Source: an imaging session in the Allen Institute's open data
# A small turn of the eye changes which cells in visual cortex answer a picture

Halfway through an hour of spotting changes in a stream of pictures, this mouse stopped working. Soon afterwards it stopped running, and its pupil narrowed. The pictures kept coming, and a partly different set of neurons in its primary visual cortex began to answer them. Some cells fell nearly silent, while others responded five times as strongly as before.

It looks as though motivation had reorganised the cortex, but two plainer things had happened. The resting eye pointed about four degrees away from the working eye, and the strongest responders are sensitive to shifts of half that size. That explains most of the cells that gained. The fading went mainly with rest itself, which weakened most responses at a given eye position and made the circuit echo after each picture. Giving up the task, as distinct from sitting still, caused no detectable loss of visual response.

## The circuit and the experiment

The 98 neurons, three of them probably duplicates, are excitatory cells 175 micrometres deep, in layer 2/3 of the primary visual cortex of a four-month-old male mouse. Cells in this layer combine input from layer 4 with signals from their neighbours, from other areas and from the brain's arousal systems. Each has a receptive field, a patch of the visual scene that moves with the eye.

The cells made the calcium indicator GCaMP6f and were imaged 31 times a second. An "event" below is a rise in calcium that implies firing; many single spikes go unseen. The neuropil, the mesh of axons and dendrites between cell bodies, gives a pooled measure of local activity, mixed with some stray screen light during pictures.

The head-fixed mouse stood on a running disc in the Allen Institute's change-detection task. One of eight natural pictures flashed for 250 milliseconds, with 500 milliseconds of grey between flashes, and licking when the picture changed earned water. Occasional flashes were omitted. Five minutes of blank screen preceded and followed the task, and a short film closed the session. The mouse had trained on other pictures and had met these in five earlier sessions, so they were recent acquaintances.

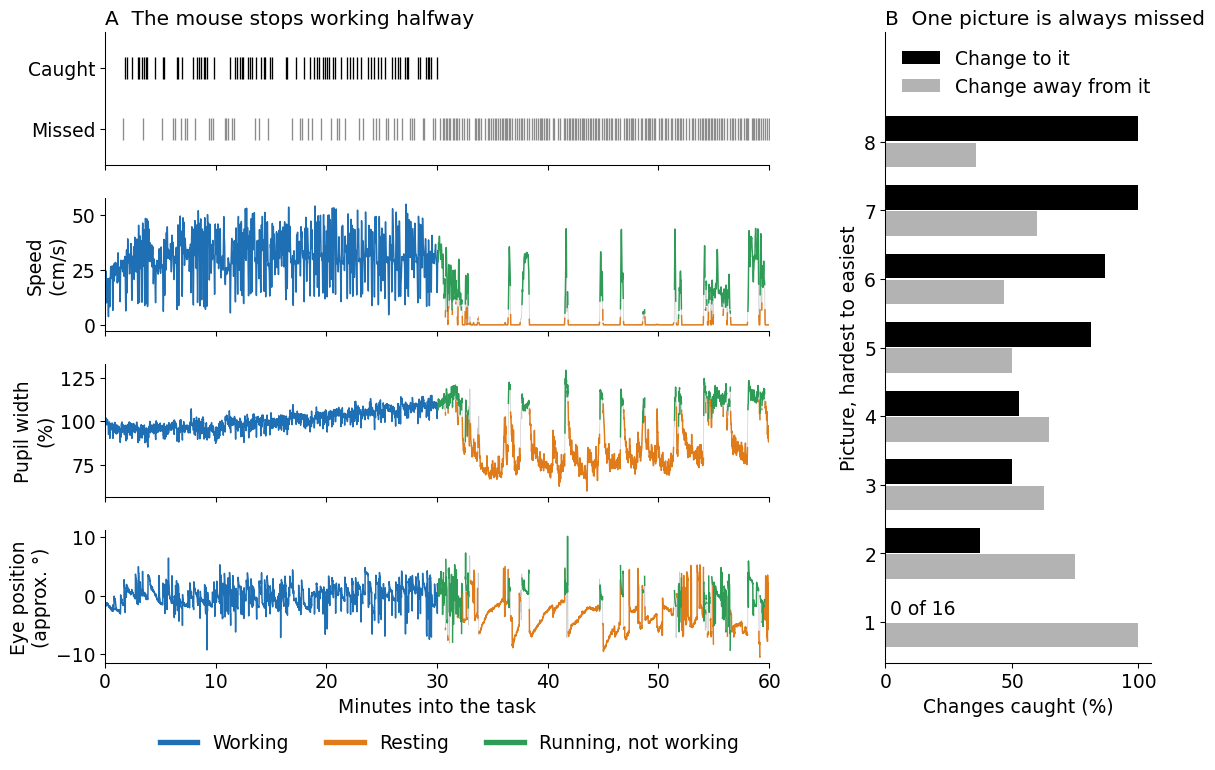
For 30 minutes the mouse ran at about 31 cm/s and caught 78 of 125 changes, against 3 false alarms in 17 sham changes. Then it caught none of the remaining 173 (panel A). It did not drift off to sleep on the job: its pupil widened by 13% over the working period and was wider still just after the last reward. It had received 0.57 ml of water and may simply have had enough.

This gives three conditions. Besides the half hour of work there were 22 minutes of rest, with the pupil 20% narrower, and 7 minutes of running without working, with the pupil 13% wider. The eye was uncalibrated, so all angles are approximate; comparisons between them are safer than their absolute size.

The pictures drove the cells sparsely. Thirty-eight cells gave a reliable average response of more than 2% in fluorescence from trough to peak, and 29 of those did so for one picture only. During work, an average flash and the gap after it brought events in just 1.6 of the 98 cells.

## Eye position governs the strongest responses

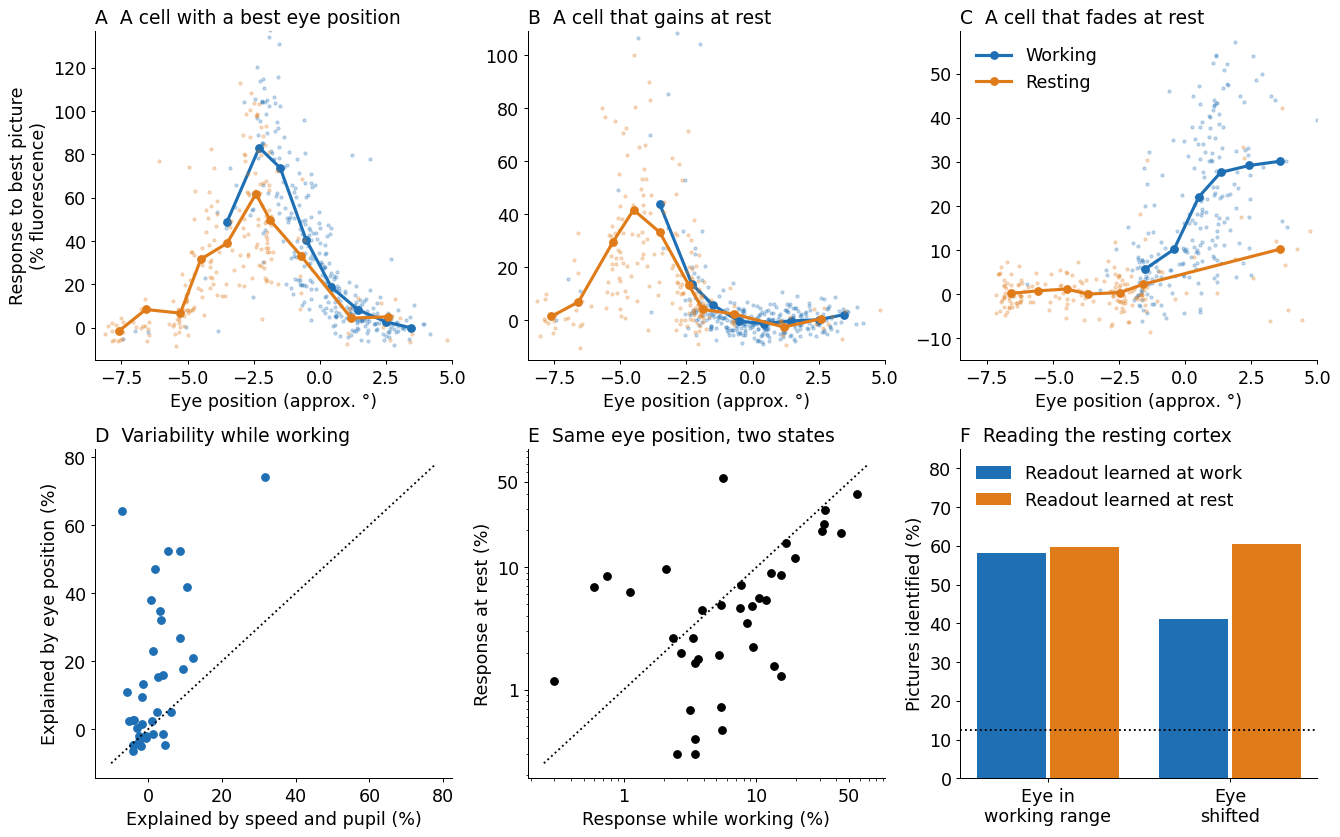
A cell's response to its best picture varied enormously from flash to flash, and much of that variation was orderly. The cell in panel A brightened by about 80% with the eye in one position and hardly at all with the eye four or five degrees to either side. Horizontal eye position mattered significantly in 29 of the 38 responsive cells. In 11 of the 12 strongest responders, moving the eye from its best position could halve the response, typically within about two degrees.

In those 12 cells, eye position predicted a median 37% of the variance on held-out flashes. Running, pupil size and task engagement together predicted at most 10%, brain movement 2% and elapsed time 1%. Within the working period alone, eye position predicted 36%, against 3% for speed and pupil (panel D shows all 38 cells). Weaker cells were much less predictable, and the median for eye position across all 38 was 6%.

The effect was immediate. When the eye jumped toward a cell's favoured position between repeats of one picture, the response rose from 0.6 to 3.3 times that cell's average. When it jumped away, the response fell from 2.4 to 0.7 times. The same eye positions did nothing for the strongest cells during ineffective pictures or on a blank screen, so these cells were not simply reporting where the eye was.

One check was less kind. Excluding flashes near saccades, licks and pauses cut the working-period figure from 36% to 5%, although two cells stayed above 70%. The working eye reached several cells' favoured positions only in brief excursions, and the exclusion removes those. Across the whole hour, with flashes near saccades and licks left out, eye position still predicted 32%.

The probable mechanism is geometry. A small rotation slides an edge or a dark patch across the excitatory and inhibitory parts of a receptive field, and the threshold for firing turns a modest change in input into a large change in output. Receptive fields were not mapped, so this is an inference. On this reading, a cell that prefers one picture really prefers one fragment of it, in one place on the retina.

## Rest shifts the eye and turns down the gain

The average response of the 38 cells barely changed between work and rest: 7.2% against 7.6%. Yet half the cells changed significantly, 8 upward and 11 downward.

The resting eye sat a median 3.7 degrees to one side, beyond the range it usually covered during work. That carried some cells into their favoured position and a few out of it (panels B and C). Each cell's dependence on eye position during work partly predicted its change at rest, with a correlation of 0.46. Five of the eight cells that gained at rest lost essentially all of that advantage when flashes were compared at the same eye position. Most losses survived that comparison: the typical fading cell still kept less than a third of its working response.

The population code moved with the eye. A linear readout trained on working fluorescence named the picture on 68% of held-out working flashes (about half from events alone), where chance is 12.5%. At rest it still scored 58% when the eye was in its working range, but only 41% when the eye had shifted far. A readout trained at rest scored about 60% in both positions (panel F). The shifted eye had left the information intact and changed which cells carried it.

The shift also hid a change in strength. At matched eye positions, 30 of the 38 cells responded less at rest, and the median cell kept 59% of its working response (95% interval 46 to 72%; panel E). Without flashes near saccades the figure was similar, 64%, but only marginally significant. A handful of cells went firmly the other way, one by nearly tenfold, so eye position and a common gain do not explain everything.

The late bouts of running separate rest from loss of interest. The 11 cells that faded at rest, to a median 25% of their working response, recovered to 97% when the mouse ran again while still ignoring the task. The eye swung back too, but the recovery held at matched eye positions. Fading dye or a slowly drifting focal plane would not reverse in this way. Across all 38 cells, responses during idle running were, if anything, larger than during work (1.3 times, not significant).

Running is known to strengthen visual responses in this layer, though the part played by inhibitory cells is debated (Pakan and colleagues, 2016). Changes in behaviour are also known to masquerade as drift in the neural code (Sadeh and Clopath, 2022). Here two such influences, arousal and gaze, together left the average almost unchanged while altering half of the responsive cells.

## The resting circuit echoes

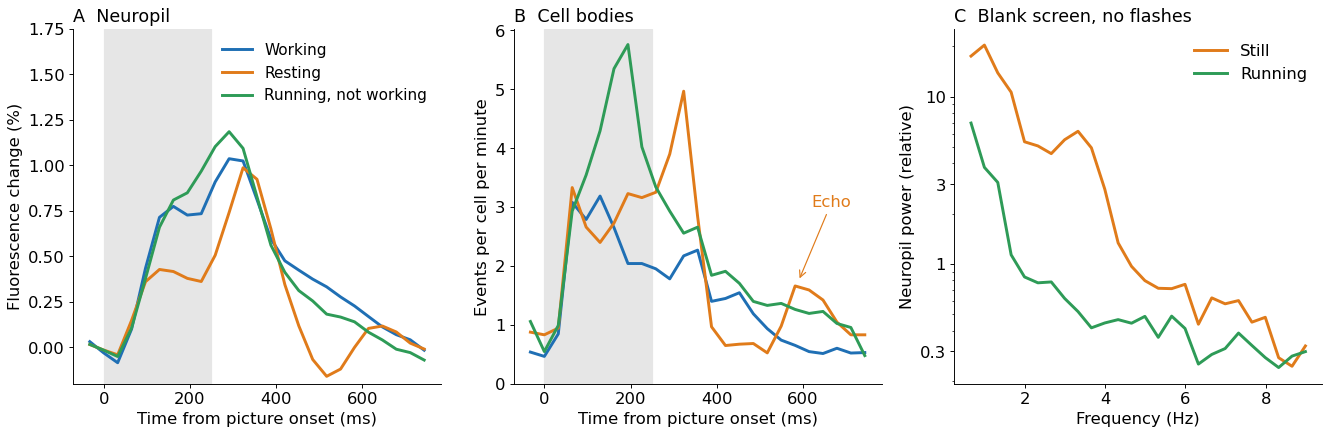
Rest changed the shape of the response as well. Events peaked about 65 milliseconds after picture onset and again at 320, just after the picture vanished. The cells then went quiet. At about 580 milliseconds, with nothing but grey on the screen, they fired a third time (panel B). Their rate doubled from the trough, from 0.7 to 1.4 events per cell per minute. Over the same interval during work, it halved.

Two cells supplied nearly half of this echo, but it was also present in the neuropil throughout the field (panel A). There, fluorescence rebounded by 0.22% at rest, while it fell by 0.21% during work and by 0.16% during idle running. The echo followed all eight pictures and came with no appreciable brain movement. It was absent after an omitted flash, although the next picture was due just as soon, which argues against anticipation.

The three peaks lie about 260 milliseconds apart, a rhythm near 4 Hz. The first two could be ordinary responses to onset and offset, but the third has no counterpart on the screen. There was a hint of a similar tempo unprompted. In under two minutes of stillness on the final blank screen, neuropil fluctuations had a secondary peak near 3.3 Hz (panel C). Power at 3 to 5 Hz was about seven times that during running, but slower fluctuations were larger and grew about as much.

Electrical recordings have found a 3 to 5 Hz rhythm in mouse visual cortex that reduces responsiveness (Einstein and colleagues, 2017) and involves the loop between thalamus and cortex (Nestvogel and McCormick, 2022). The echo is plausibly a rebound from inhibition in that loop. A 250-millisecond flash may suit it especially well, since onset and offset arrive one cycle apart. That is a guess, and one rebound does not prove an oscillator. Unlike the rhythm in the 2017 study, which appeared at both high and low arousal, this echo was seen only at rest.

## The cortex registers changes that the mouse ignores

Even while working, the mouse had a striking blind spot (first figure, panel B). It caught all 29 changes to its two easiest pictures, and none of the 16 changes to its hardest. It barely broke stride for those, slowing by less than 5 cm/s compared with 34 cm/s for a caught change. Yet it caught all 16 changes away from that same picture, where about 11 would be expected from the pictures that replaced it. The animal could evidently tell the pictures apart, but acted in only one direction.

The neuropil did register the neglected arrivals, responding 1.9 times as strongly to them as to repeats of the same picture. The cell bodies gave no reliable extra response, with 0.6 events between them in the first quarter second against 1.1 to 4.6 for changes to other pictures. This was also the picture they identified least well, on 42% of flashes, so weak sensory evidence may have contributed.

More generally, the extra response to a change did not depend on the mouse using it. In the first quarter second, a changed picture evoked 2.4 times the activity of the preceding flash during work, 2.2 times at rest and 2.8 times during idle running. During work, caught and missed changes evoked responses of indistinguishable overall size.

Adaptation is the likely source: repetition weakens the inputs serving one picture, and a new picture recruits fresh ones. The mouse's one-way errors suggest that it licked for an increase in some quantity, such as contrast, rather than for any difference. That too is a guess, and the total activity of these cells did not reliably track such a quantity.

## A third of the responsive cells wait until the picture has gone

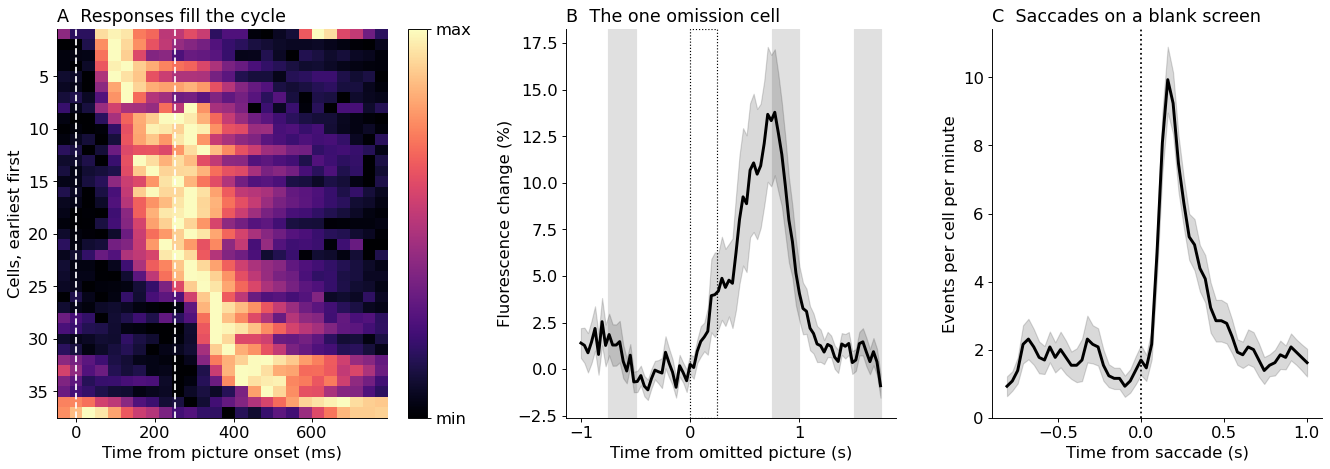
The cells took their turns in a repeatable order (panel A). Twenty-five reached half their peak while the picture was on, between about 50 and 250 milliseconds, with a median near 120. Twelve did so only after it ended, between 285 and about 610 milliseconds. One more, described below, preferred the grey. Timing measured in separate halves of the trials agreed to a median of 7 milliseconds. Even cells that preferred the same picture were spread out, in one case over more than half a second.

Early and late cells treated a change differently. Early cells answered the first flash of their picture a median 1.6 times as strongly as its later repeats. Late cells gave 0.8 times, with no sign of a boost. The groups are small, so this difference (p = 0.02) is suggestive.

For a receptive field, the return to grey is a stimulus in its own right, since a dark patch brightens and a bright one dims. Most late cells probably respond to that reversal, or rebound from inhibition. Either way, the layer carries a picture-specific signal well into the gap between flashes.

## The only omission cell prefers a blank screen

Just one of the 98 cells responded reliably when a flash was left out. Its fluorescence climbed through the gap, by about 10% on average, until the next picture cut it off (panel B). It produced events on a quarter of omissions.

That could pass for a signal of violated expectation. But the same cell produced 54 events a minute on the blank screen before the task and 36 a minute afterwards, when no picture was due. During the flashes it managed only 5 to 7. The simplest account is that pictures suppress it and an omission gives it time to recover. Omission responses are known to be rare in excitatory cells in this task, and common in a class of inhibitory cells, the VIP neurons, when pictures are familiar (Garrett and colleagues, 2020).

## Quiet cells are mostly waiting for something else

Sixty cells had no substantial response to any of the eight pictures. The 30-second film reliably drove 35 of them, raising their event rate to a median of about nine times that during the task. It drove only 16 of the 38 picture cells, so responding to the pictures gave no advantage in responding to the film.

That leaves 25 cells with no substantial response to either. Seventeen were faintly locked to the flashes, and eight showed no locking to anything shown. All 25 produced at least one large calcium transient, and their signals were no noisier than the rest. They were living cells whose preferred features probably never fell on their receptive fields. Cells that never fired would have gone undetected, so the quiet fraction is likely an underestimate.

The eye could also stir the circuit with no picture present. After 82 saccades on the blank screen, the event rate rose nearly fivefold, peaking about 160 milliseconds later (panel C), with four cells supplying half the events. The neuropil brightened by 1%, about as much as for a picture, and did so equally in the 14 saccades free of changes in speed or brain position. Visual cortex is known to receive a non-visual saccade signal from the pulvinar nucleus of the thalamus (Miura and Scanziani, 2022). That signal can begin before the eye moves, however, whereas this burst followed the movement. The screen's edges sweeping across the retina could equally have caused it.

## What one session can say

These results come from one field of cells in one mouse that quit once. Running and a wide pupil came together and cannot be separated, and nothing was manipulated, so the mechanisms remain interpretations. Within those limits, the picture and the direction of the eye did most to set the strongest responses. Rest weakened most cells, nearly silenced a few and changed the circuit's rhythm. The biggest event in the animal's hour, its decision to stop working, left the cells' signal of a changed picture intact.

